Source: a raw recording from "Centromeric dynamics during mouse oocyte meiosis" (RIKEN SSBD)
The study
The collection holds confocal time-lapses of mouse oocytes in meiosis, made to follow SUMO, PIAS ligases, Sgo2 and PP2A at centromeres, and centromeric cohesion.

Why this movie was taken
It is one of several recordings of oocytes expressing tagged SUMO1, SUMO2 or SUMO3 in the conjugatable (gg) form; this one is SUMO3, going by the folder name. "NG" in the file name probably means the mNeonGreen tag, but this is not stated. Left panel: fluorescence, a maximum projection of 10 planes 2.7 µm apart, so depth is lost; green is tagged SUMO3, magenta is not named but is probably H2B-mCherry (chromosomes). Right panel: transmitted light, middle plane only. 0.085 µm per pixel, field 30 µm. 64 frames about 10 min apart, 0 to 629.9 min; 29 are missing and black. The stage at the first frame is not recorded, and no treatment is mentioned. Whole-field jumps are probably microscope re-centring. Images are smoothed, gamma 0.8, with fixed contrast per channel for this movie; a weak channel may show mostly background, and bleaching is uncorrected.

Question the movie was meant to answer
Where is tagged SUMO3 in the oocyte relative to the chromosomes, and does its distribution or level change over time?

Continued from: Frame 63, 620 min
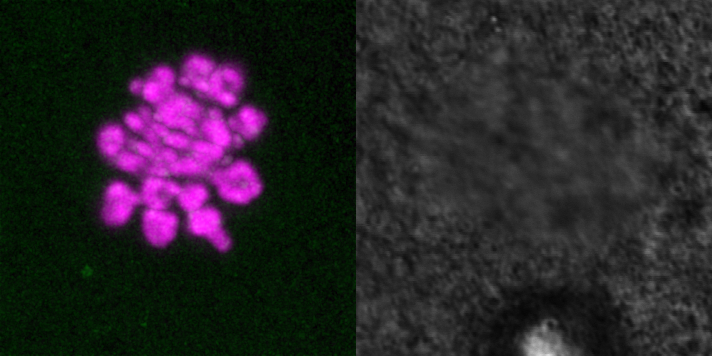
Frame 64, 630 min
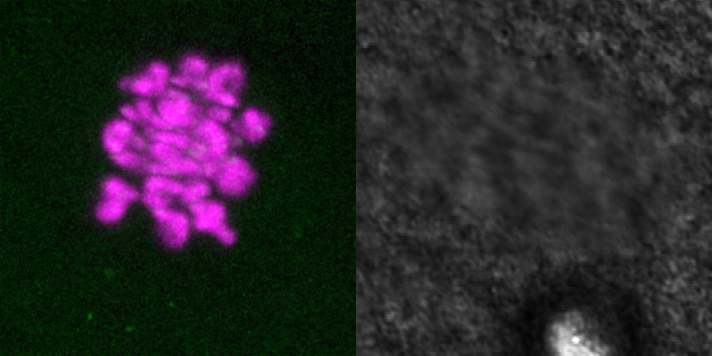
The oocyte ends the recording still in metaphase I-like order with its homologs joined: its bivalents shift only slightly, and no two chromosome groups part. Most outer bivalents keep their neighbours, and the central rods turn at most 5-10° further, so the larger swing seen by 620 min has slowed. The granule-poor spindle region is again clearly elongated along the rods, about 27 by 14 µm, so the spindle has probably swung back toward the image plane. The clearest ring on one flank now looks filled in, while a neighbouring ring opens into an arc touching other bodies. Small rotations or depth shifts of individual bivalents probably explain both, rather than loss of chiasmata. The large droplet moves about 3 µm while the chromosomes hardly do, so cytoplasm is streaming or rolling around a steadier spindle.

Tagged SUMO3 remains on the bivalents at its 600-620 min level, with a bright patch among the central rods that cannot be assigned to centromeres, while the cytoplasm keeps brightening. Overall, this movie shows nuclear SUMO3 lost at envelope breakdown, brief foci in chromatin and nucleolar remnant, a low point at 170-300 min, then gradual re-accumulation along bivalents during congression and, from about 500 min, in the cytoplasm. The late signal covers chromosomes broadly, with only a few brighter tips.

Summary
A prophase-arrested mouse oocyte stores tagged SUMO3 in its nucleus, probably as a mix of free and conjugated protein, with concentrations around the nucleolus and in compact bodies (0 min). The nuclear pool rose by roughly 45% over 20 min. The oocyte then resumed meiosis between 20 and 40 min: its envelope broke down, the pool dispersed, and chromatin condensed into bivalents as the nucleolus disassembled. Foci on or beside chromatin faded by 70-90 min, and the SUMO3-filled nucleolar remnant was gone by 170 min.

The bivalents then spent hours in prometaphase I. They took on a shared rod orientation from about 230 min, probably under bipolar spindle tension, while others lay scattered around them and swung one way and back (330-370 min). Congression narrowed the set along the rod axis from about 18 µm at 370 min to 12 µm at 450 min and 10 µm at 490-520 min. Later rounded views probably show a tilted spindle, since its granule-poor region shortened and lengthened again. At 630 min, about 10 h after breakdown, homologs had not visibly separated. Spindle, kinetochores and cohesin are inferred, not labelled.

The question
The movie answers this partly. Tagged SUMO3 is nuclear and perinucleolar at 0 min, lies in foci on or beside chromatin and in the nucleolar remnant at 40-50 min, is weak by 90 min, and is lowest on chromosomes at 170-300 min. It then returns: faintly from 330 min, doubling by 420-450 min, and reaching over four times its low level by 600-630 min, while probable H2B rose only about 30%. A fixed spill-over therefore cannot explain it. One sibling SUMO3 oocyte shows a similar fall and return; two others do not, though display contrast differs between movies. In fixed mouse oocytes SUMO-2/3 also lies on chromosomes before and at metaphase I (PMC11496499).

The late signal covers bivalents broadly. Bright spots at a few tips from 480 min are well above noise and could be centromeric, but no centromere marker confirms it and most tips lack them. Dilution, desumoylation, synthesis and bleaching cannot be separated, and tagged protein may not mirror endogenous SUMO3.

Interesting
1. SUMO3 on bivalents recovers as they congress. New conjugation to chromosomal proteins, or simply more tagged protein, could explain it. The rise is fairly certain, its cause is not. A conjugation-deficient SUMO3, SUMO E1 or PIAS inhibition, and a centromere marker would test this.

2. The round SUMO3 body at 70-90 min is most simply the shrinking nucleolus, about 6, 3 and 2 µm wide at 40, 50 and 70-90 min. The size sequence is clear; identity between 50 and 70 min is likely. Nucleolar markers would settle it. PML bodies are thought to be absent from mouse oocytes (PMC9194678).

3. Cytoplasmic SUMO3 fell after 170 min, then rose over sixfold between 490 and 630 min. Other oocytes in the set also brighten late. Continued synthesis or deconjugation could explain it; so could autofluorescence or detector drift, since the chromatin-channel background rose too. Uninjected controls would help.

4. Homologs remained together about 10 h after breakdown, whereas three sibling SUMO3 oocytes had separated them by about 8.5 h. Checkpoint signalling, or imaging and expression stress, could delay anaphase, or this may be normal variation. Longer recordings, Mad2 and securin reporters, and Mps1 inhibition would distinguish these.

